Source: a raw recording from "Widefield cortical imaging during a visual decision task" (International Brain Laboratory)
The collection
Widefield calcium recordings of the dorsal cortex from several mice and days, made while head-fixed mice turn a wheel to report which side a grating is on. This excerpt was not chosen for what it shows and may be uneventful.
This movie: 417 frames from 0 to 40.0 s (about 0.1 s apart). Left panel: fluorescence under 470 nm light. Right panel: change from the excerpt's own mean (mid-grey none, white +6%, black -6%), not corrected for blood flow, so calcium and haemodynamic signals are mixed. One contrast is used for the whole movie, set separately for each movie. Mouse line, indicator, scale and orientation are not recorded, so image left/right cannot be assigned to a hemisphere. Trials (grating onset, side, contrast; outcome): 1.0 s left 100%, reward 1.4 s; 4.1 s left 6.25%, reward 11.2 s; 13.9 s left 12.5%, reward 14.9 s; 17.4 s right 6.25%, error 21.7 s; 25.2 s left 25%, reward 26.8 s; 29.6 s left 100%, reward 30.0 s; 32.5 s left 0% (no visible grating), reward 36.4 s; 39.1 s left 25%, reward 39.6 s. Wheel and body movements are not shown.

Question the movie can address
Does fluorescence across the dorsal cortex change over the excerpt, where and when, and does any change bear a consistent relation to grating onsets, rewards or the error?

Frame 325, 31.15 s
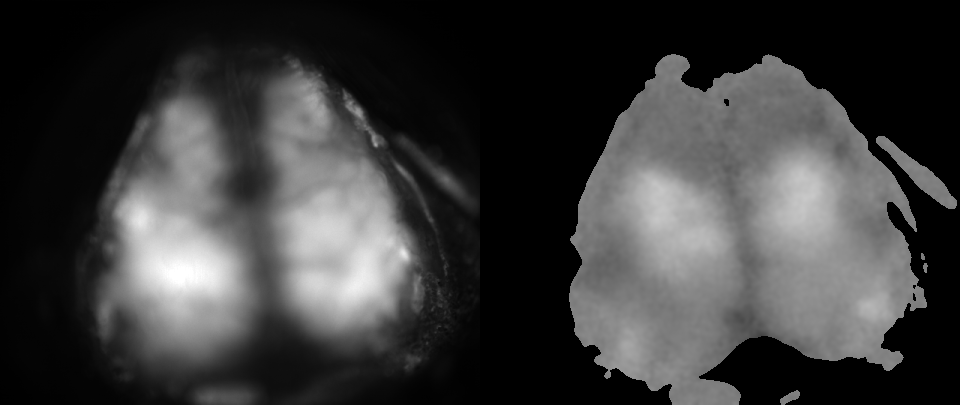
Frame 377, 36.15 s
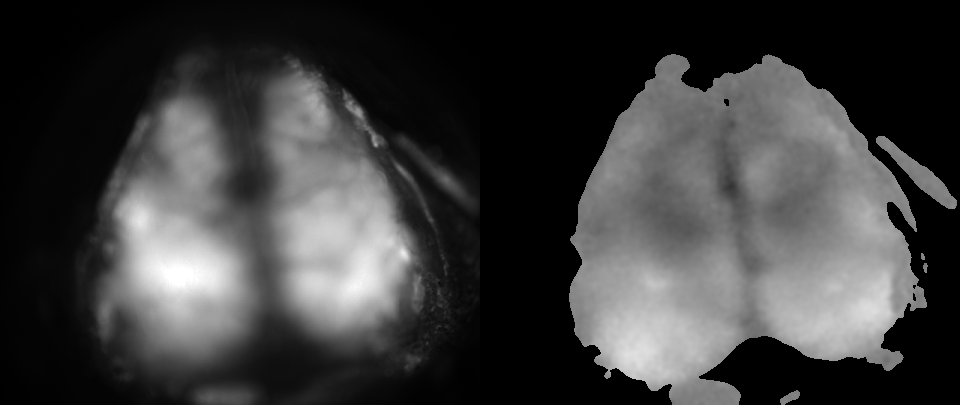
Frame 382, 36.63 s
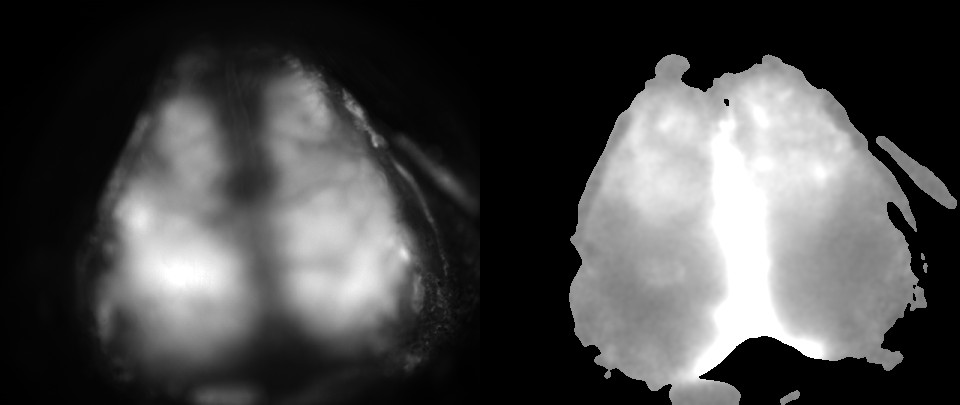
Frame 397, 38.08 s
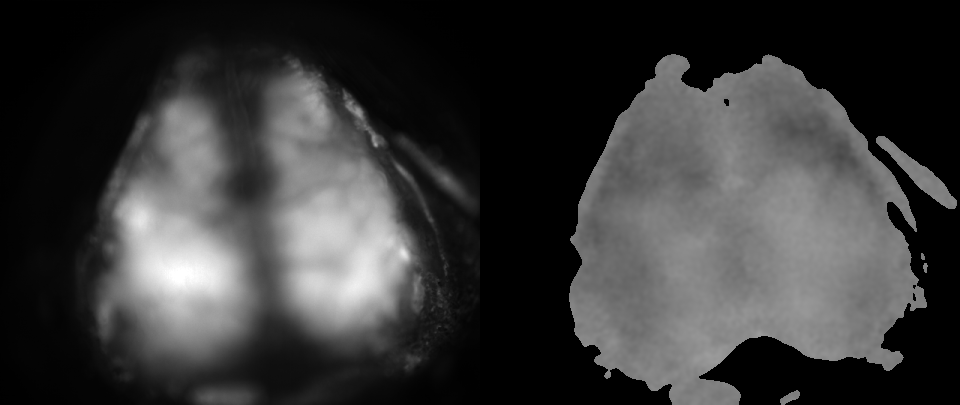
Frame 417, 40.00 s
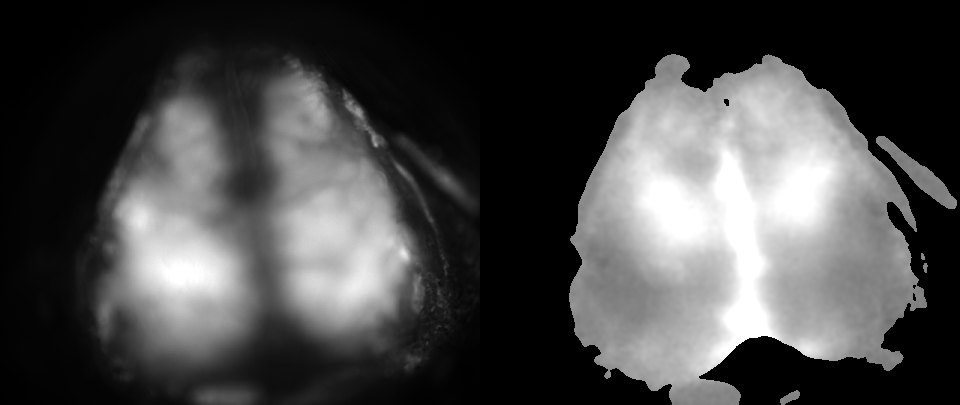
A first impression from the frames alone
Posterior cortex builds up with no visible grating, then swaps abruptly with frontal cortex at the answer. Seen: on the 0% contrast trial posterior cortex rises on both sides from about 34.5 s to about +4% at 36.15 s, then falls to about 1% by 36.63 s as frontal cortex rises. Bilateral posterior rises also occur late in the waits at 9.71 and 20.77 s. Established: no visual pattern was present, and ordinary blood inflow is too slow for the final drop. Inference: visual areas may carry a waiting, expectation or arousal signal that ends with movement. The final drop could partly be mechanical, because the sinus surges in the same frames.

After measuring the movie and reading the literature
Front-over-back cortex shift at the answer, any contrast
When a mouse gives its answer the front of the cortex brightens relative to the back in nearly every trial (56 of 59), whereas the back-of-cortex build-up and sudden fall seen in one no-grating trial occurs at only 8 of 61 answers, somewhat more than chance and mostly with a grating visible, so it is not a signature of waiting without a stimulus.

What cannot be tested comes first: there is no wheel, pupil, eye or violet-channel record, so neither movement nor blood flow can be confirmed as cause. The zero-contrast test came out against the first reader's idea and the waiting test was inconclusive.

The event itself is real. On the trial with no visible grating, posterior cortex on both sides rose from about 0.15% at 34.5 s to 3.2% at 36.1-36.25 s, then fell to 0.5% by 36.63 s while frontal cortex went from near zero to 4.4%. Raw fluorescence agrees. The fall is smooth and bilateral; image shift predicts under a fifth of it. Excerpt-mean subtraction cancels in such before/after differences.

I counted answers in six movies from three mice. The firm result is relative: posterior fell against frontal at 56 of 59 answers, and frontal rose at 56 of 59, each about 48% at all times (p<0.001 pooled). It is significant in five movies and a trend in one (06-07, p=0.068). Posterior cortex fell absolutely at only 34 of 59, mean change -0.04% (p=0.75). The shift is therefore mainly a frontal rise.

The build-up is not specific to waiting without a grating. Zero-contrast answers show no mean ramp (p=0.86, n=11). Long-wait ramps (+1.25%, p=0.079, n=9) vanish after whole-field subtraction (p=0.83). Of 53 large posterior rises, 39 had their half-rise outside a trial; the reader's companion rises were over 0.5-0.9 s before the answer.

Evidence against plain coincidence: a ramp of 2% followed by a fall of 1.5% occurred at 8 of 61 answers against 2.5 expected (p=0.001), and at 7 of 60 without this trial (p=0.005), but with no excess when the fall must be 2% (p=0.21). Six of those eight had a visible grating. Rises were also denser per second inside trials (0.30 against 0.20/s), where gratings may contribute. Level-matched falls were larger at answers in FD_24 (p=0.013) but not over all mice (p=0.10). A modest active reduction of visual-area signal at the answer therefore remains possible.

The best account is ongoing bilateral fluctuation meeting answer-linked frontal activation. The nearest opened papers report widespread movement-related activity in a wheel task (PMC8324299) and bilateral ongoing fluctuations during stillness (PMC6510533). What is left as possibly new is the minority ramp-and-fall, unproven. Seen: timing, place, counts. Untested: cause, and any mouse beyond these three.

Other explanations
(a) Answer/movement actively reduces visual-area activity when it is high. For: 8 of 61 answers against 2.5 expected; FD_24 falls from above 1% exceed level-matched falls (-1.37 vs -0.76±0.27, p=0.013, n=12); focal bilateral maps in selected events (chosen for large falls). Against: level-matched falls in all mice p=0.10 (>1%, n=17) and 0.23 (>2%, n=7); after a ramp >=2% only 8 of 15 answers fall by 1.5% or more, mean -1.21, against 28% of away samples, mean -0.80 (overlapping samples); no enrichment at the 2% fall threshold. About 35%, compatible with the main account.

(b) Waiting/expectation ramp. For: FD_24 pre-answer rise +0.75% without the index trial (p=0.010); nine long waits +1.25% (p=0.079); higher rise rate inside trials. Against: both lost after subtracting whole-field signal (p=0.25, 0.83); zero-contrast trials null; long waits ending at 11.2 and 21.7 s show no ramp; ramps on 06-07 (36.1-37.3 s) and 06-09 (from 33.2 s) began before the grating, though that could be between-trial waiting. About 15%.

(c) Blood flow. Possible for the 2 s whole-field-sharing ramp, about 25% for a major part; too slow to be the main cause of the 0.4 s drop (established knowledge).

(d) Mechanical/motion. Predicts -0.2/-0.5% of -2.8/-2.6%; about 5% for the posterior drop; the sinus surge may well be mechanical (inference).

(e) Visual input or eye movement: untestable; gratings could raise posterior signal in 6 of the 8 cases.

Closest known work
Nearest: PMC8324299 (Zatka-Haas 2021), opened in passages. Same: wheel-turn visual task, widespread movement-related widefield activity; a caption (Fig 2 suppl 1c,d) lists average maps for zero-contrast Go and NoGo trials, which may show this shift; figure not viewed. Differs: trial averages, no posterior ramp-then-fall in passages read.
PMC6510533 (Shimaoka 2019), opened in passages. Same: strong bilateral ongoing fluctuations while the wheel is held still; they did not affect detection behaviour. Differs: no fall at the answer in passages read.
PMC7758730, opened in passages: visual-cortex 3-6 Hz fluctuations and engagement; differs, not a 2 s ramp.
PMC10120783, opened in passages: movement onset changes cortex-wide fluorescence; differs, walking, widespread increases at start.
PMC8186564 (Orsolic 2021), opened in passages: choice execution signals widespread, expectation modulates motor cortex; differs, stimulus-evoked.
PMC12408363 (IBL), opened in passages: same task, different question.
Left as new: only the minority (8 of 61) posterior ramp-and-fall at the answer, not established.

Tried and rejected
Display scaling and rigid motion as causes. Zero-contrast specificity (p=0.86) and long-wait ramp (p=0.079 raw; 0.83 after whole-field subtraction). Absolute posterior fall at all answers: p=0.75; at nine long waits p=0.024, driven largely by 36.4 s here and 21.8 s on 06-08. Level-matched falls: p=0.10, 0.23; FD_24 p=0.013. Ramp-and-fall grid with nine thresholds: p from <0.001 to 0.32 with the index trial, 0.001 to 0.58 without; I quote the middle threshold. About 60 tests in a check and further ones later are uncorrected, so p of 0.01-0.05 is weak. My earlier draft gave 13 trial and 13 post-answer rises; the counted values are 14 and 12. The front-over-back shift was a trend only on 06-07 (p=0.068, 8 of 11). Excerpt mean as baseline, 8-bit coding and ROI averaging: baseline cancels in before/after differences and large-area ROIs average coding steps; they could not make a posterior fall beside a frontal rise. The 40 s excerpt can exaggerate one striking trial, hence the counts. First script failed on a missing module.

